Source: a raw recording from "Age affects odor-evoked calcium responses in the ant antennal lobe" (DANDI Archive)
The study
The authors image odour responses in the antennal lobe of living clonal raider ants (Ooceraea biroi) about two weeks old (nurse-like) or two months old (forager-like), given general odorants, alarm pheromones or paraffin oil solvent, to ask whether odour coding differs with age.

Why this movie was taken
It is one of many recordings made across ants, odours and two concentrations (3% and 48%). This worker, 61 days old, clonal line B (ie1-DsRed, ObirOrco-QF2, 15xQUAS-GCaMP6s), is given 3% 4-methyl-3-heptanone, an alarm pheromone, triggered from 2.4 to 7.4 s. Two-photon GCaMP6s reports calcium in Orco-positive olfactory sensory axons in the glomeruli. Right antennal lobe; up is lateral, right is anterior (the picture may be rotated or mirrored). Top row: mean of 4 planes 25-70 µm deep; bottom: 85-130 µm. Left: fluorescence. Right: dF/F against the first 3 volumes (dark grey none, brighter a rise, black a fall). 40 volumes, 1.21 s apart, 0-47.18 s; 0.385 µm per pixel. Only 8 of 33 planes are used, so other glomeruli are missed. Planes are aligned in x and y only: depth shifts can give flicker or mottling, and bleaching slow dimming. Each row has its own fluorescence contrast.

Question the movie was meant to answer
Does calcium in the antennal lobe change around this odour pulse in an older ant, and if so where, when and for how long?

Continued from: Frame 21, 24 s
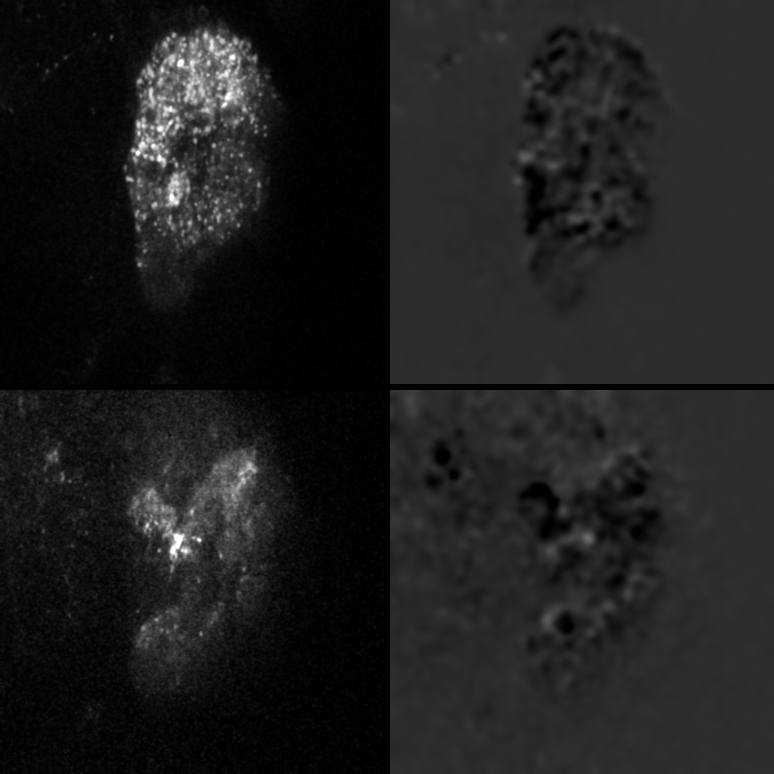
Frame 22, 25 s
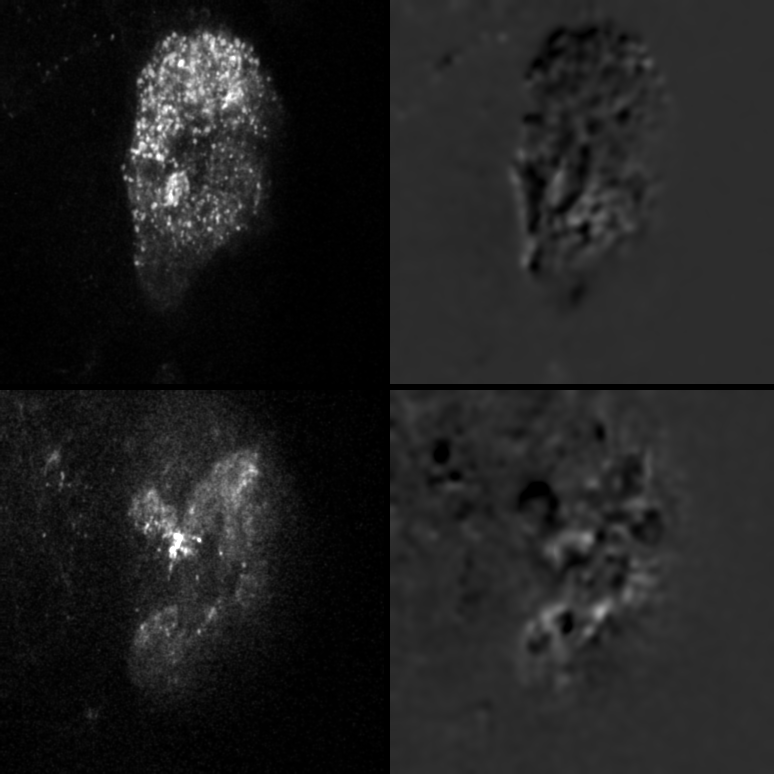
The sensory axons still show no convincing alarm-pheromone response about 18 s after the valve closed, although the deep lobe brightens in several places within one volume. The medial neuropil regains a light lateral border around dark spots, a bright strip appears between it and the lobe's anterior edge, and the terminals near the ring glomerulus show streaky light patches. New calcium entry could do this, but without fresh odour it would have to reach several separate sites together and stay beside dark edges rather than fill whole glomeruli.

The arrangement recalls 11 and 17 s, so the brain has probably passed back towards that depth. The central cluster supports this with a stronger light arc above a dark crescent, as does the shallow lobe, where the posterior margin and bright medial patch gain parallel light and dark stripes. The dark cap on the small rounded patch persists. Spontaneous firing remains possible but is hidden beneath this movement.

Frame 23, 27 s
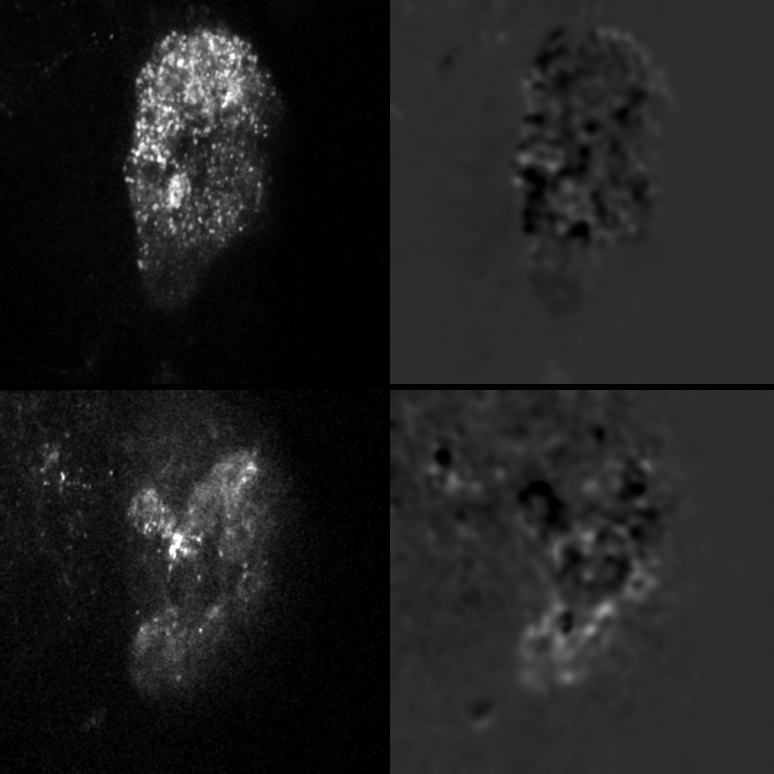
The sensory axons still show no convincing alarm-pheromone response about 19 s after the valve closed, but the deep medial neuropil now holds a rise for two volumes. Its light lateral border persists from 25 s and spreads medially into a network around dark gaps, while the strip towards the lobe's anterior edge also stays bright. Calcium entering terminals along glomerular borders could look like this, so its duration matters. However, the onset is very late, and no single glomerulus fills.

The ring glomerulus reappears beside it in fluorescence and dF/F, as in earlier depth shifts. The central cluster's broad light arc breaks into small spots around dark patches, and the cap on the small rounded patch extends into its anterior hook. In the shallow lobe, parallel stripes give way to dark spots medially and a thin light anterolateral rim. The brain has probably moved again, with a new slice of medial neuropil entering the sampled planes.

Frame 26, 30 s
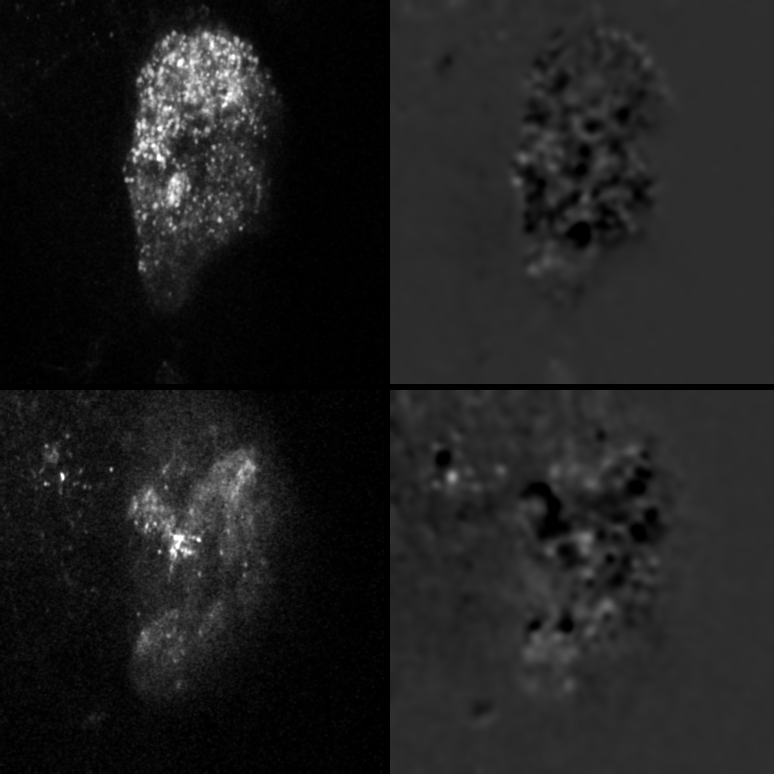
The sensory axons still show no convincing alarm-pheromone response about 23 s after the valve closed, although the deep medial neuropil produces the longest rise of its own so far. It stays light from 25 to 29 s, filling in more evenly at 28 s. Clearing calcium could explain such a gradual fade, but by 30 s two dark spots break its lateral side while a weaker rise remains medially. A light region that shifts within the neuropil beside new dark spots fits a changing tissue slice better than one glomerulus loading and emptying, though weak, late firing cannot be excluded.

The ring glomerulus fades alongside it from 28 s. Posterior to the lobe, a small spot and a scatter of beads beside the compact structure appeared within one volume at 27 s and hold steady, about 25% above baseline, through 30 s. Because the structure itself stays dark next to them, another part of its processes has probably entered the sampled planes, although steady late calcium there is possible. Beside the central cluster, a compact light spot holds from 28 to 30 s, but against dark flanks at a bright edge, where displacement is likelier. In the shallow lobe, the medial dimming peaks at 28 s, then breaks into spots.

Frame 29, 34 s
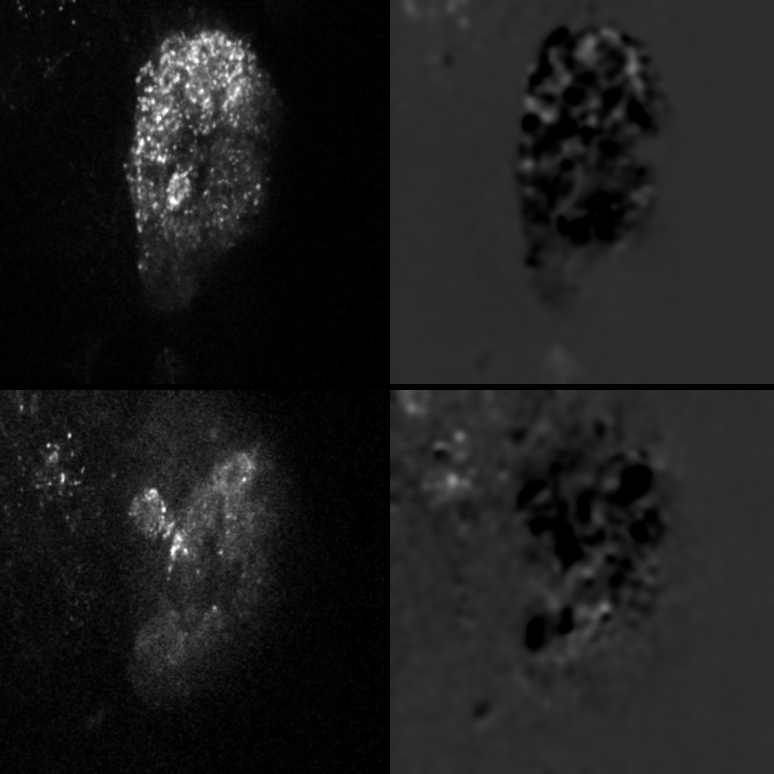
The sensory axons still show no convincing alarm-pheromone response almost 27 s after the valve closed. From 30 to 33 s the brain stays fairly still, a useful test: the main deep structures barely move, and no glomerulus fills with a new rise. The medial neuropil strengthens modestly along its posterior side. By 34 s most of its rise is gone, with a dark patch in its place; such abrupt loss after about 8 s suits a tissue slice leaving the sampled planes better than slow calcium clearance.

Much else changes in that volume, the largest jump of the recording so far. The central cluster loses most of its branches, average fluorescence falls by roughly a tenth at both depths, and new spots brighten posterior to the lobe. The small rounded deep patch and the shallow medial patch sharpen into ovals, but the lobe as a whole matches no earlier volume closely, so the brain has probably jumped to a depth not sampled before. Widespread inhibition could lower terminal calcium, but would not sharpen these outlines.

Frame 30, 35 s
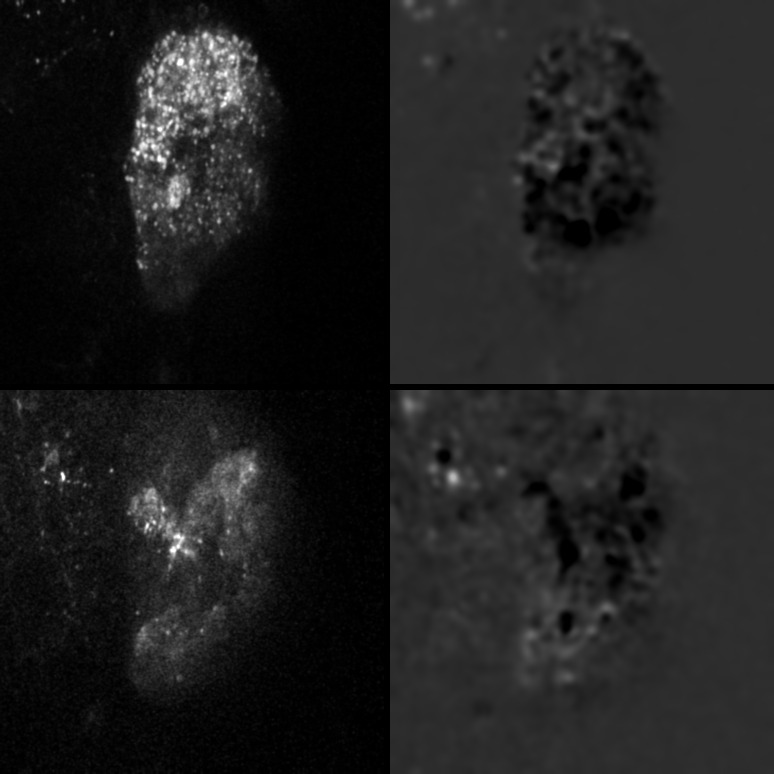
The sensory axons still show no convincing alarm-pheromone response almost 28 s after the valve closed, and the dimming that spread at 34 s largely reverses within one volume. The medial neuropil loses its posterior dark patch and regains a patchy light border around one remaining dark spot. If its earlier rise had been calcium slowly clearing, it should not vanish and then partly return without new odour, so a tissue slice re-entering the sampled planes fits better.

Other structures switch back too. The central cluster recovers its star-like branches, the small rounded patch returns from broad dimming to a cap and anterior hook around a restored centre, and the shallow medial patch blurs. Brief widespread inhibition might dim and release terminals, but would not redraw these outlines. The brain has probably moved off its 34 s depth, though incompletely: the shallow lobe's medial side stays dark, as does part of the deep anterior patch.

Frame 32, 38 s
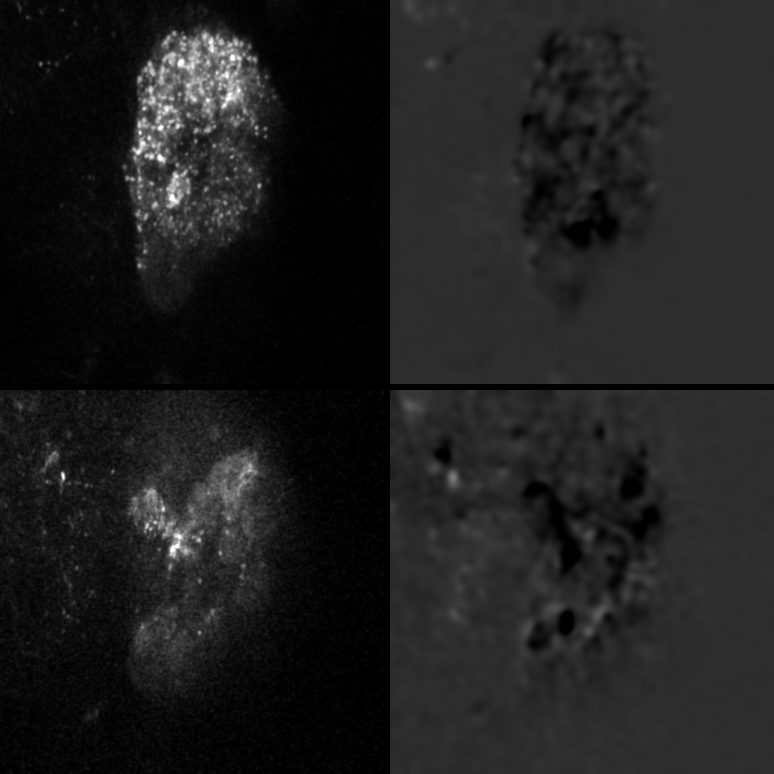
The sensory axons still show no convincing alarm-pheromone response about 30 s after the valve closed, and the medial neuropil's second rise has also collapsed. Its patchy light border at 35 s is almost gone at 36 s, and by 38 s a second dark spot lies posterior to the one that persists throughout. Terminals that lose signal this fast, without filling a glomerulus first, again suggest a changing tissue slice rather than calcium clearing.

The shallow lobe moves the opposite way: its deep medial dimming holds through 36 s, then shrinks by 38 s to two adjoining dark spots within a weaker, more even mottling. Bleaching may contribute to that broad dimming but cannot explain the recovery. On the deep lobe's anterior side, a thin light arc and strip appear beside dark bands, as displaced borders would. The cap and hook on the small rounded patch remain, so the brain probably has not regained its baseline depth.

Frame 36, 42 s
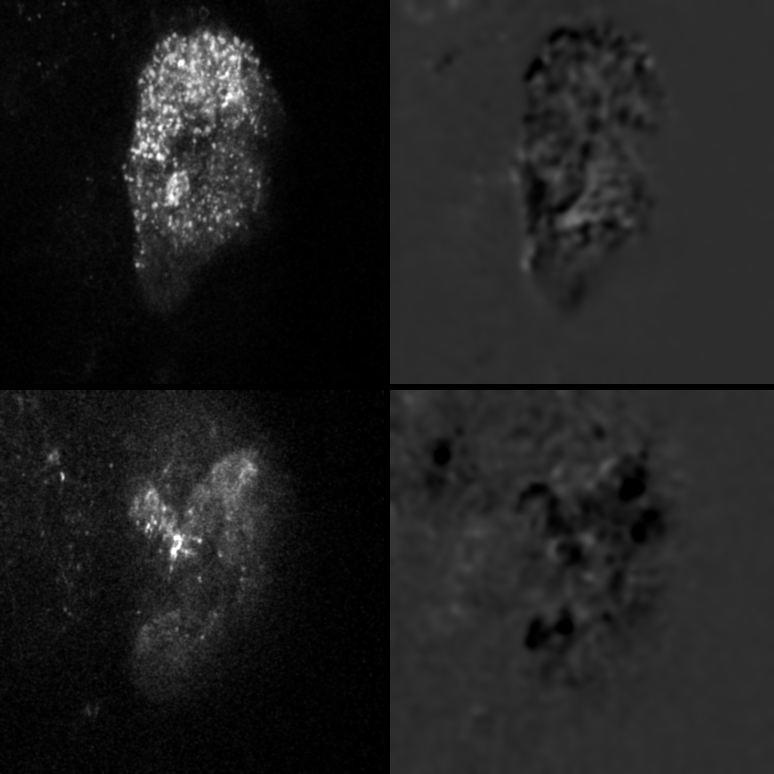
The sensory axons still show no convincing alarm-pheromone response about 35 s after the valve closed, although the shallow lobe ends the interval with a new candidate. Its two dark medial spots shrink at 39 and 40 s as a light streak opens beside them. The region darkens at 41 s, then at 42 s a mottled rise spreads through the terminals medial and anterior to the bright patch. Spontaneous calcium entry is possible, but the rise fills no single glomerulus, has a dark border beside the patch and recalls the brief rise there at 23 s, so a returning tissue slice is likelier.

The small rounded deep patch recovers over the same volumes: its dimming eases from about 12% below baseline at 39 s to about 4% at 41 and 42 s, with only a thinner cap and hook left along its lateral and anterior margin. The brain has probably moved closer to its baseline depth without reaching it. The paired dark spots in the medial neuropil nevertheless persist throughout, so some displacement or bleaching there seems lasting.

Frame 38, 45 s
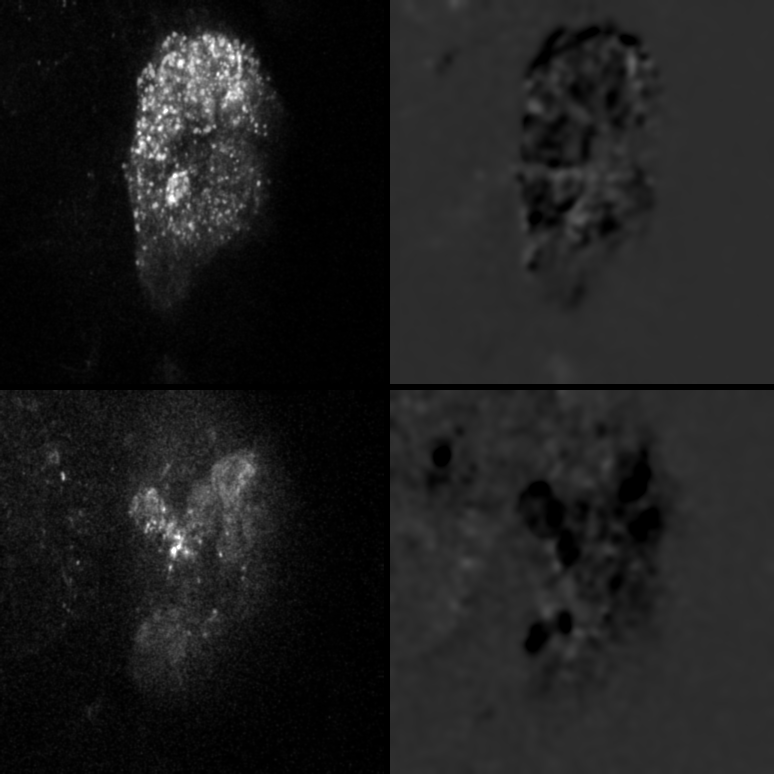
The sensory axons still show no convincing alarm-pheromone response about 38 s after the valve closed, and the shallow candidate from 42 s fails its test. At 44 s the rise medial and anterior to the bright patch persists, and that patch gains a light arc beside a sharp dark band, much as at 22 to 23 s. By 45 s the arc has faded and the rise is patchy among dark spots, while the lobe's lateral rim darkens. A straight light strip also crosses the lobe with dark tissue beside it; firing terminals would follow glomeruli, so the brain probably jerked during scanning.

The deep lobe changes in the same volume. The small rounded patch goes from cap and hook to broad dimming, about 18% below baseline, which now runs into the central cluster, and the anterior side of the deep lobe darkens with it. This repeats the 39 s arrangement, so a return to that depth fits better than inhibition. The paired dark spots in the medial neuropil persist.

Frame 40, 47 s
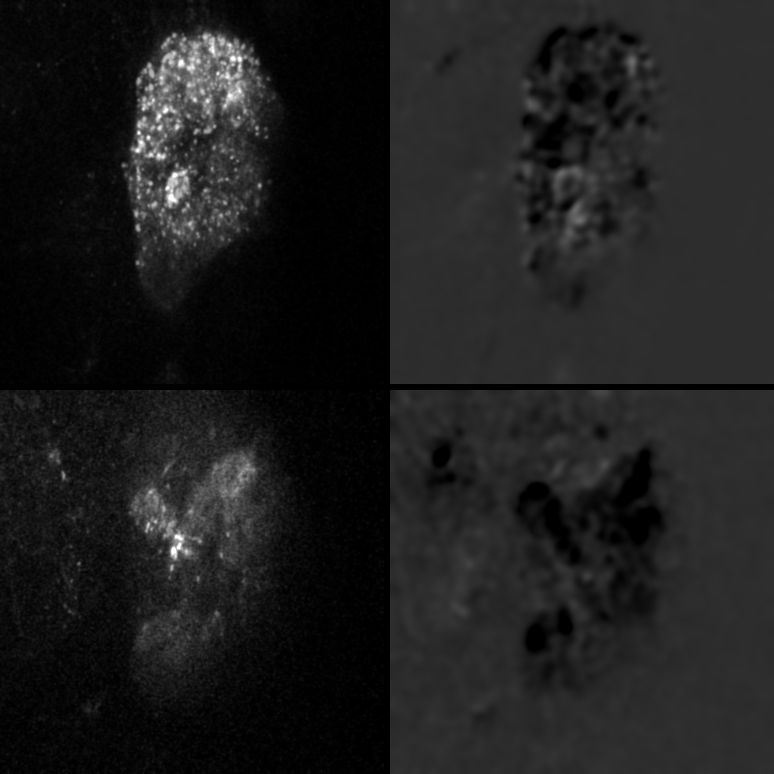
The sensory axons finish the recording without a convincing alarm-pheromone response in any glomerulus, almost 40 s after the valve closed. The shallow medial patch's terminals form a light ring again at 47 s, with a rise just medial and anterior, as at 22 to 23 s. Spontaneous calcium entry is possible and its persistence cannot be tested, but at 46 s this region was mostly dark while the lateral lobe dimmed less, and at 47 s both reverse. The small rounded deep patch also changes, from broad dimming to a cap and then a cap with a long hook towards the central cluster, so depth shifts remain likelier.

Across the movie, no glomerulus fills and stays bright in time with the odour. The one rise with that timing lay outside the lobe, in the compact posterior structure from 7 to 10 s; it is now dark, and whether it was calcium or displacement stays open. Dark areas that persist, such as the paired spots in the medial neuropil, probably reflect lasting displacement, perhaps with bleaching. A weak response, or one in unsampled planes, could be missed, so this single trial cannot show that forager-aged ants lose sensitivity to 4-methyl-3-heptanone.

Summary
Orco-positive sensory neurons carry odour signals from the antenna to their terminals in the lobe's glomeruli, where calcium entry triggers transmitter release. GCaMP6s reports that input, not the lobe's output. At 0 s, resting fluorescence outlines terminals throughout the shallow lobe, in one bright medial patch and, deeper, in a small rounded patch, a bright central cluster and dimmer neuropil.

During the trigger (2.4-7.4 s), no glomerulus fills and holds a rise. The only sustained change near that time lies outside the lobe: a compact, branched posterior structure rises about 40% at 7-8 s, is still about 30% up at 10 s and is near baseline at 11 s. A small ring at the deep anterior edge appears at 8 s, vanishes by 10 s and recurs at 11, 15, 17-23 (weak after 18 s) and 25-28 s. The medial neuropil stays light from 25 to 33 s, loses most of that rise at 34 s and partly recovers it at 35 s. Light and dark borders usually change together, with the largest jump at 34 s, so the brain is probably shifting repeatedly in depth. By 47 s much of the deep lobe is dimmer than at baseline, probably from displacement plus some bleaching.

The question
The movie answers only partly: it shows no convincing, sustained calcium response in any sampled glomerulus, but cannot exclude a weak or brief one. The method can show one: in another 61-day-old ant given the same odour, a shallow glomerulus rose about 50% during the pulse, and in an ant given 48% ethylpyrazine a deep glomerulus more than doubled and stayed bright. Here the ring glomerulus at 8 s is not such a response, because its brightness follows the rest of the deep lobe's movement pattern closely (correlation 0.90). The shallow medial ring at 22-23 and 47 s, and the medial neuropil's rise from 25 s, come too late to link to the pulse. The posterior structure is the best candidate by timing, but it is not a lobe glomerulus and could be displaced tissue. A single trial, unsampled planes and no solvent control here prevent any conclusion about age.

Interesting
1. The posterior structure's rise does not follow the lobe's movement pattern. In this ant's other recording with the same odour it rose about 70% and faded over many seconds, and a similarly placed structure rose about 50% in the ant given ethylpyrazine; with isopropanol this ant's structure only dimmed. Stimulus-linked calcium in a neurite, or a body movement set off by the stimulus, could explain this. Its abrupt fall at 11 s, and the bright beads beside it from 27 to 36 s without odour, favour some displacement. Solvent trials with a calcium-insensitive label would separate these, and tracing would show what it is.

2. The deep lobe appears to revisit similar depths: the arrangement at 11 s recurs near 17-18 and 25 s, and the shallow lobe's at 23 s recurs at 47 s, whereas 34 s resembles no other volume closely. Gut, muscle or haemolymph pumping could drive this. Movement is likely, its cause unknown. Faster imaging alongside body video would test both.

3. The ring glomerulus and the shallow medial patch have brighter rims than centres, suggesting that sensory terminals concentrate in the outer layer, as in honeybees (PMC4148592). I am moderately confident, because plane averaging can distort shape. High-resolution stacks with a synaptic co-label would test it.

4. The shallow medial patch and deep central cluster are brighter at rest than their neighbours. Denser axons, stronger reporter expression or higher resting calcium could explain this. Comparing GCaMP antibody staining with resting fluorescence, then silencing antennal input, would help separate these.

